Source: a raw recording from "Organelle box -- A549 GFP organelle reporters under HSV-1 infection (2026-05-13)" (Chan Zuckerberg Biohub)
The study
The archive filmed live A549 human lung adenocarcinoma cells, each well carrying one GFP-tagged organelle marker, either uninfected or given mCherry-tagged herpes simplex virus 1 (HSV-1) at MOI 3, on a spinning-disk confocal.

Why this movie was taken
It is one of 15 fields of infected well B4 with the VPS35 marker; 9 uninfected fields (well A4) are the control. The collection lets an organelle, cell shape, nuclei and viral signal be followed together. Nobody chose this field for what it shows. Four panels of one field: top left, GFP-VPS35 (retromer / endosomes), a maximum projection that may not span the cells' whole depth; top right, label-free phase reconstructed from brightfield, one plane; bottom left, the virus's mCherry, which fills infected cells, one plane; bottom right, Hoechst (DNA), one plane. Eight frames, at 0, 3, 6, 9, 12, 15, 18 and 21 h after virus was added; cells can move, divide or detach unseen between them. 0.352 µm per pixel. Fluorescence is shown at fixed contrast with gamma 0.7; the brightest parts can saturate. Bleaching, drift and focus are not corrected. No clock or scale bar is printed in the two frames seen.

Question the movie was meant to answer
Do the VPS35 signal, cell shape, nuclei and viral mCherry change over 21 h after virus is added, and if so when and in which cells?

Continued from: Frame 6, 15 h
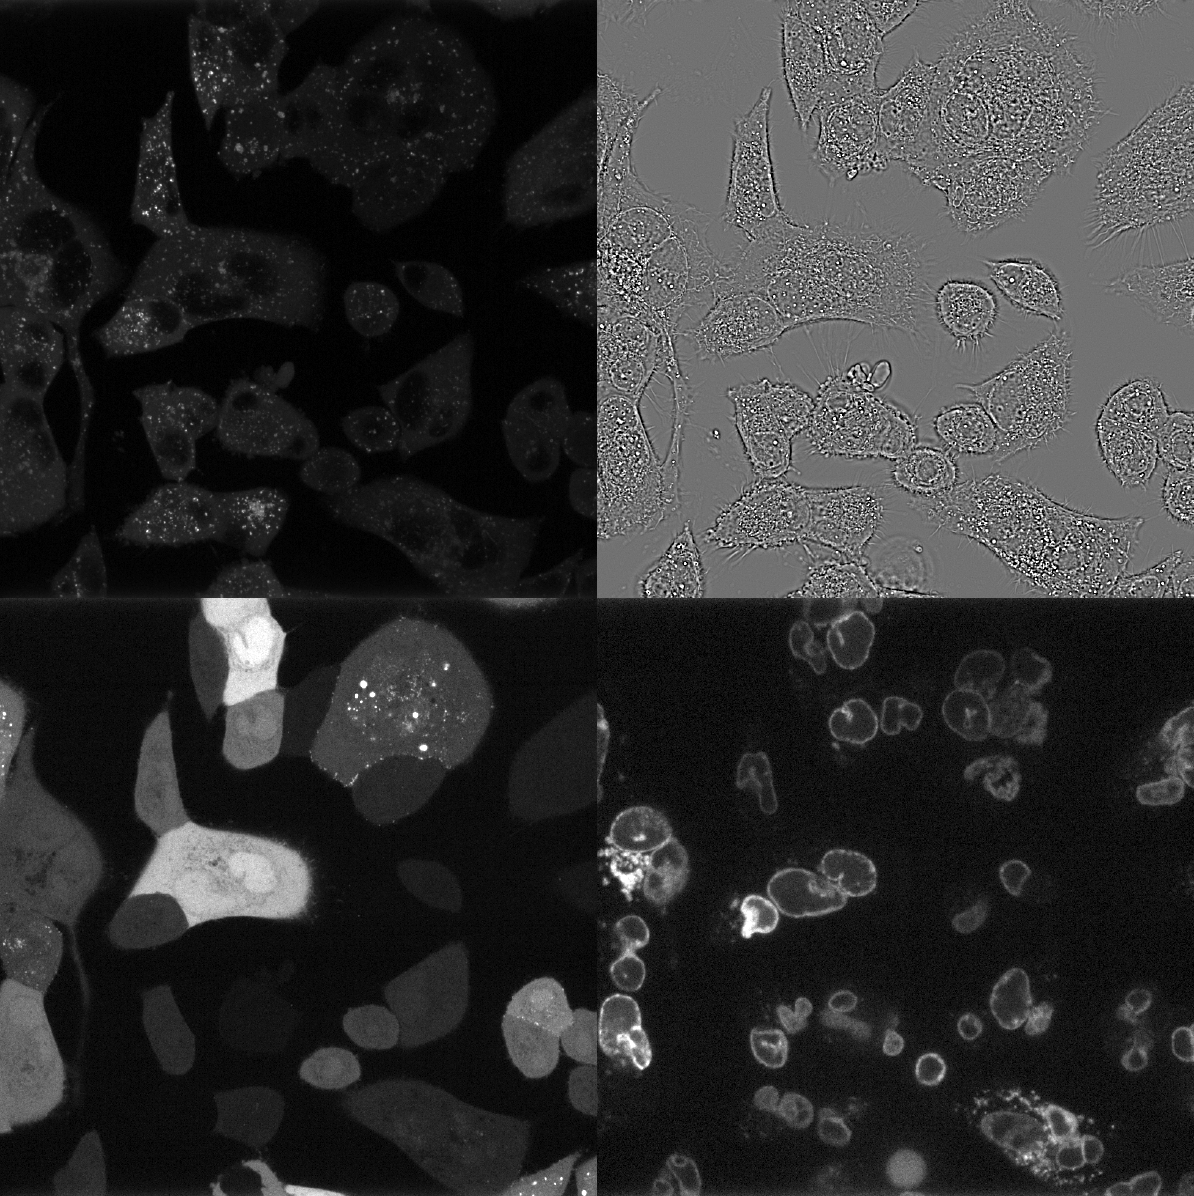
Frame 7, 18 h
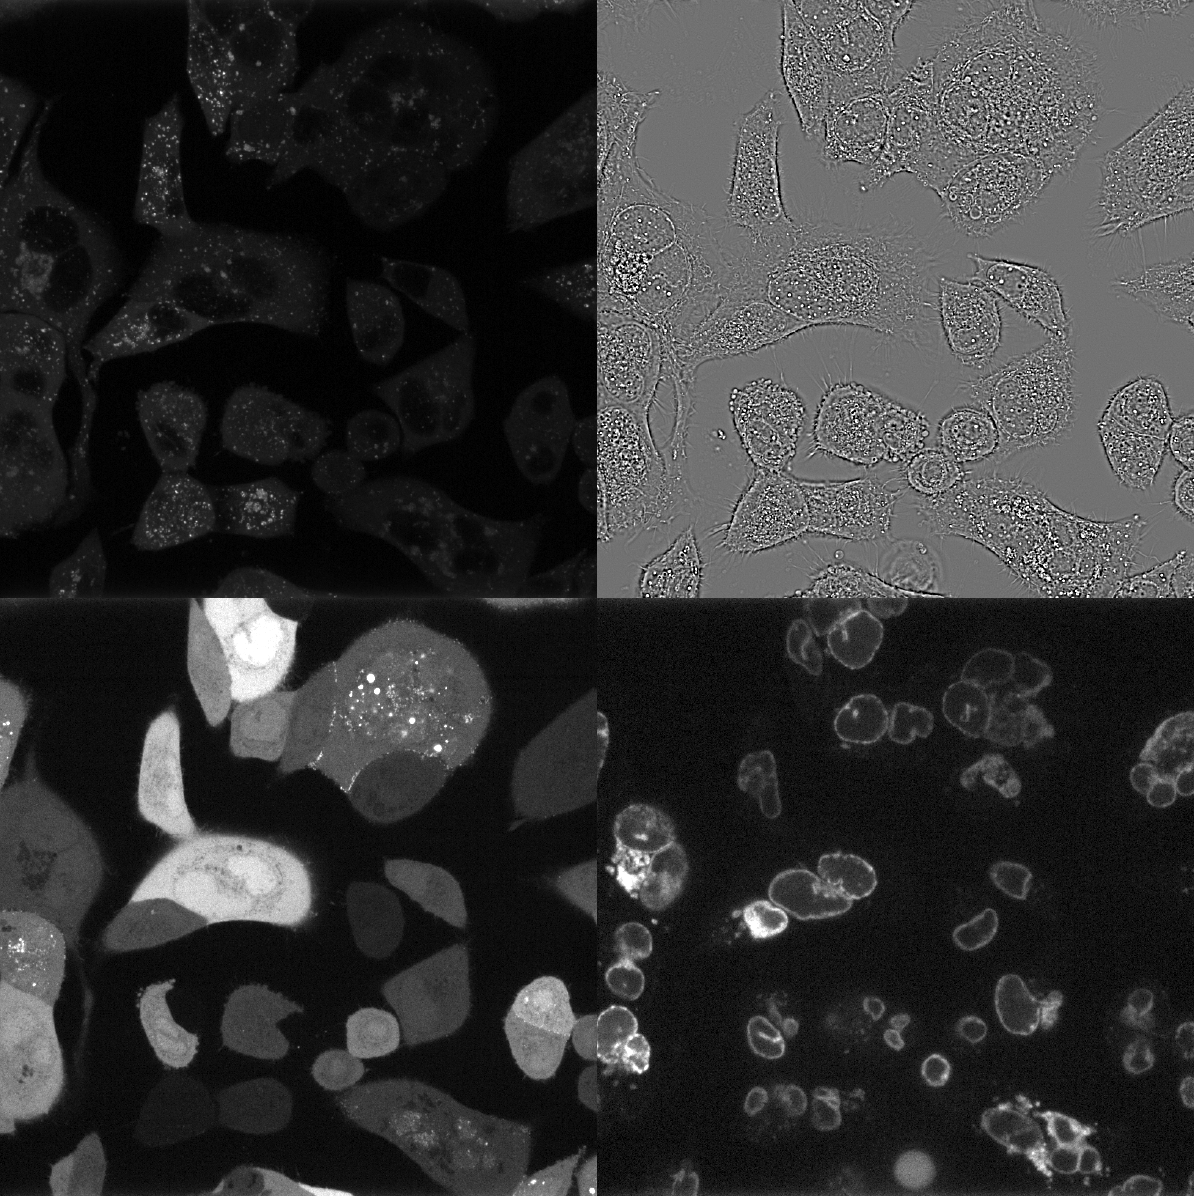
HSV-1 expression is still spreading and rising, but each cell follows its own schedule. The tapered cell and the top cells' left neighbour have brightened strongly in mCherry, while the central cell rises more slowly, partly because it is near saturation. At lower left, mCherry stops abruptly where dark cells are pressed into positive ones, again arguing against cytoplasmic mixing.

The syncytium's specks now also line its contact with the dimmer bridging cell. That suggests virions or viral proteins gathering at junctions, a possible route for cell-to-cell spread, though transfer is not visible. The bridging cell keeps its own notched nucleus and a sharp boundary with the brighter cell on its other side, so it remains a separate cell spread between them. In the large multinucleate cell at lower right, faint nuclear specks have multiplied, echoing the syncytium at 12 h.

A rounded cell at right has respread as mCherry becomes clearly detectable, so rounding was not terminal. Nearly half the nuclei now have rims brighter than their centres.

VPS35 puncta dim in the tapered cell but stay dense in the brightening left neighbour and the low-mCherry lower pair. Across the field the signal keeps falling, so loss is gradual and uneven rather than a late switch.

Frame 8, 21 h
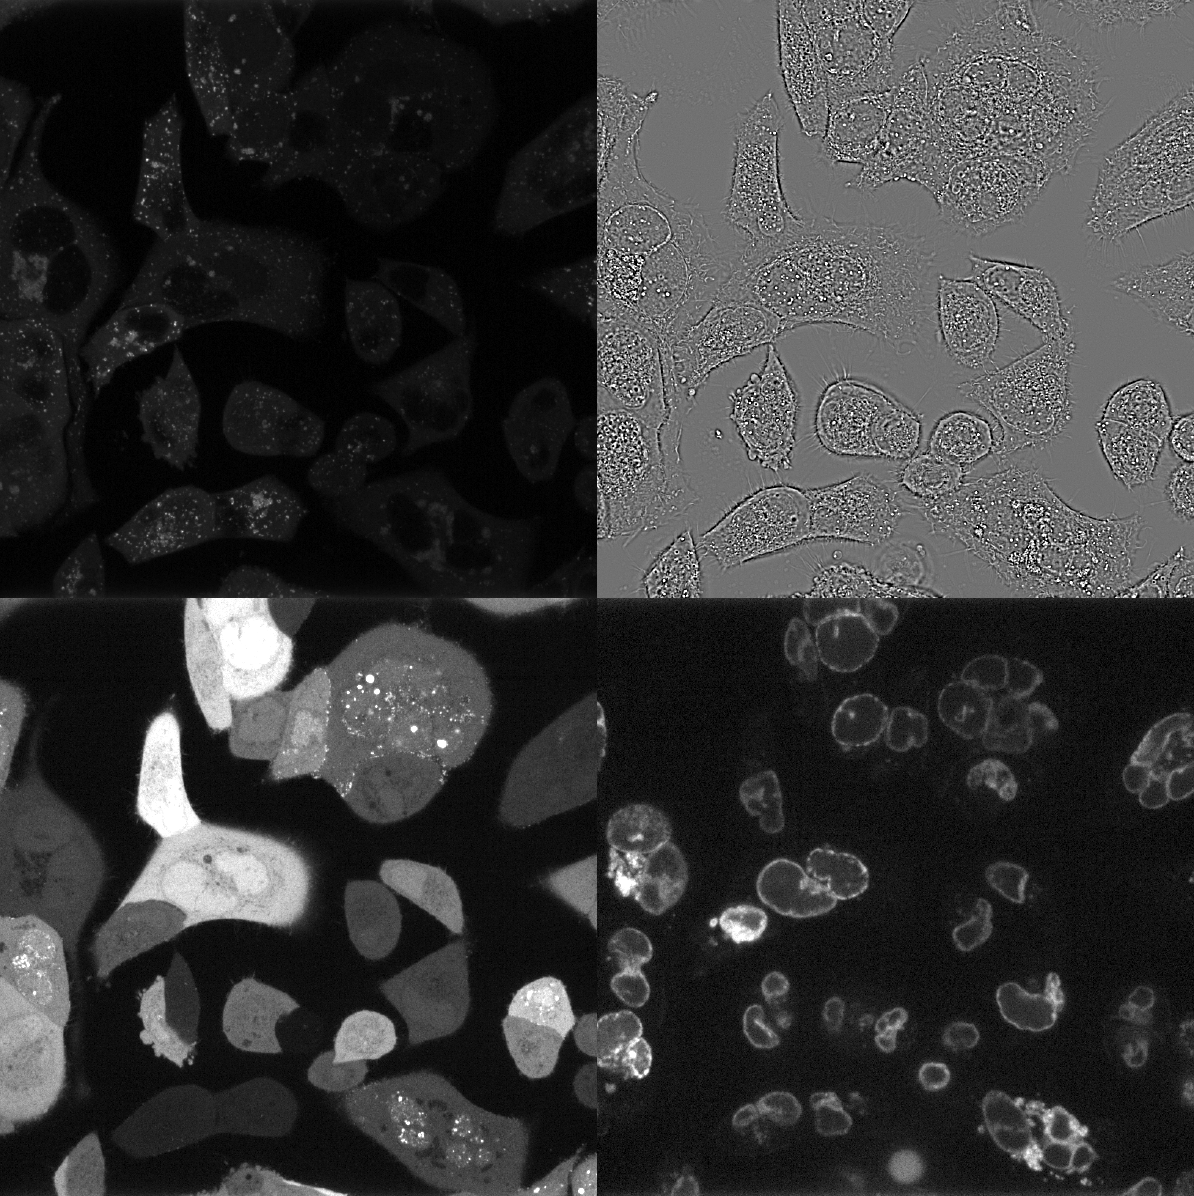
HSV-1 expression is still rising cell by cell. The bridging cell, dimmer than the syncytium at 18 h, is now clearly brighter, especially over its nucleus, while both keep a sharp boundary. Its rise therefore probably reflects its own infection rather than shared cytoplasm. Specks stud its contact with the syncytium and part of its free margin; virus may have crossed there, but late expression after initial infection fits too.

In the multinucleate cell at lower right and a cell at the left edge, specks have thickened into clusters over nuclei, the pattern the syncytium showed at 12 h. Rounded cells at right carry bright specks too, so many nuclei are not required. The central cell has plateaued near saturation.

The dark partner of the blebbing crescent-shaped cell now shows faint mCherry, leaving very few dark cells. Cells now cover roughly 40% of the field, while uninfected fields have closed to nearly full cover.

VPS35 puncta fade in the brightening top-left neighbour and thin most in the central cell. They persist in the near-saturated tapered cell, but its VPS35 signal has also fallen by about 40% since 9 h, far more than the roughly 10% in uninfected cells. Field-wide, signal within cells is down 57% since 0 h, against 20 to 28% uninfected. Infected cells therefore lose GFP-VPS35, both punctate and diffuse, at different rates; the cause is not shown.

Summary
HSV-1 delivers its genome to the nucleus and turns the cell to viral expression and DNA replication; retromer, marked by VPS35, meanwhile sorts cargo from endosomes. Through 3 h these A549 cells crawled and reshaped without detectable mCherry. By 6 h many had contracted, broken contacts and left retraction fibres, still essentially before reporter expression. mCherry filled roughly a dozen cells at 9 h, rose steeply at 12 h and reached most cells by 15 h, each on its own schedule. Hoechst-rimmed, dim-centred nuclei appeared at 9 h and became common by 15 to 18 h, fitting replication compartments that push host chromatin outward (PMC6832731). A multinucleate cell at upper right, probably enlarged by virus-driven fusion between 6 and 9 h, carried mCherry specks over nuclei from 9 h, then more widely and along its margins at 15 to 18 h. Other cells, some small and rounded, also made nuclear specks. Some contracted cells respread, so rounding was not necessarily death. VPS35 remained punctate but lost more than half its signal, unevenly.

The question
Largely answered by comparison with three uninfected fields. Viral mCherry is essentially absent at 0 to 6 h, present in a subset at 9 h, and in most cells by 15 to 21 h; the uninfected fields stay dark. Nuclei change, with suggestive rims at 6 h, clear ones in some positive cells at 9 to 12 h, and many by 15 to 18 h; uninfected nuclei show almost none. Shape changes from 6 h, before most cells express the reporter: cover falls from 83% to about 40% over 21 h here, and also falls in a second infected field, while uninfected cover rises from about 60 to 67% to over 90%. Contraction therefore goes with infection, although only one well of each kind was compared. VPS35 also changes: its mean signal within cells falls 57% here and 53% in the second infected field, against 20 to 28% uninfected, and the density of puncta halves, against a fall of 5 to 15%. The excess loss is evident by 6 to 9 h, and areas bright in mCherry tend to have less VPS35 by 21 h. Bleaching explains only part. Host shutoff, in which viral vhs cleaves host mRNAs and host transcription declines (PMC7925104), could reduce the GFP-tagged protein, but limited projection depth in rounded cells may contribute, and none of this tests retromer function.

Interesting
1. VPS35 gathers in patches among nuclei, from about 15 h in the syncytium and clearly by 21 h in the multinucleate cells at left and lower right. In the left cell the patch holds steady while the surrounding cytoplasm fades, and it coincides with Hoechst-bright granules that exclude mCherry, so lysosomal material or autofluorescence could contribute; the syncytium lacks such granules. Endosomes may also collect around shared microtubule-organising centres or viral assembly sites. Test with full-depth stacks, untagged cells, lysosome, centrosome and capsid markers, and nocodazole.

2. mCherry brightness and specks do not track each other: the bright central cell is mostly diffuse, although it has two nuclei, while the dimmer syncytium is rich in specks. Nucleus number cannot explain this, because small rounded cells at right also have specks. Cells may differ in stage or assembly, or the specks may be aggregates. I am confident of the difference, not its cause. Test with capsid staining, electron microscopy and a viral polymerase inhibitor.

3. Positive and dark cells stay sharply separated, while specks line the syncytium's contacts as its bridging neighbour brightens between 18 and 21 h. Virus may cross junctions, but late initial expression fits equally well, since at MOI 3 most cells should meet virus at the start; confidence in transfer is low. Test with faster imaging, two-colour viruses and neutralising antibody, which often spares junctional spread.

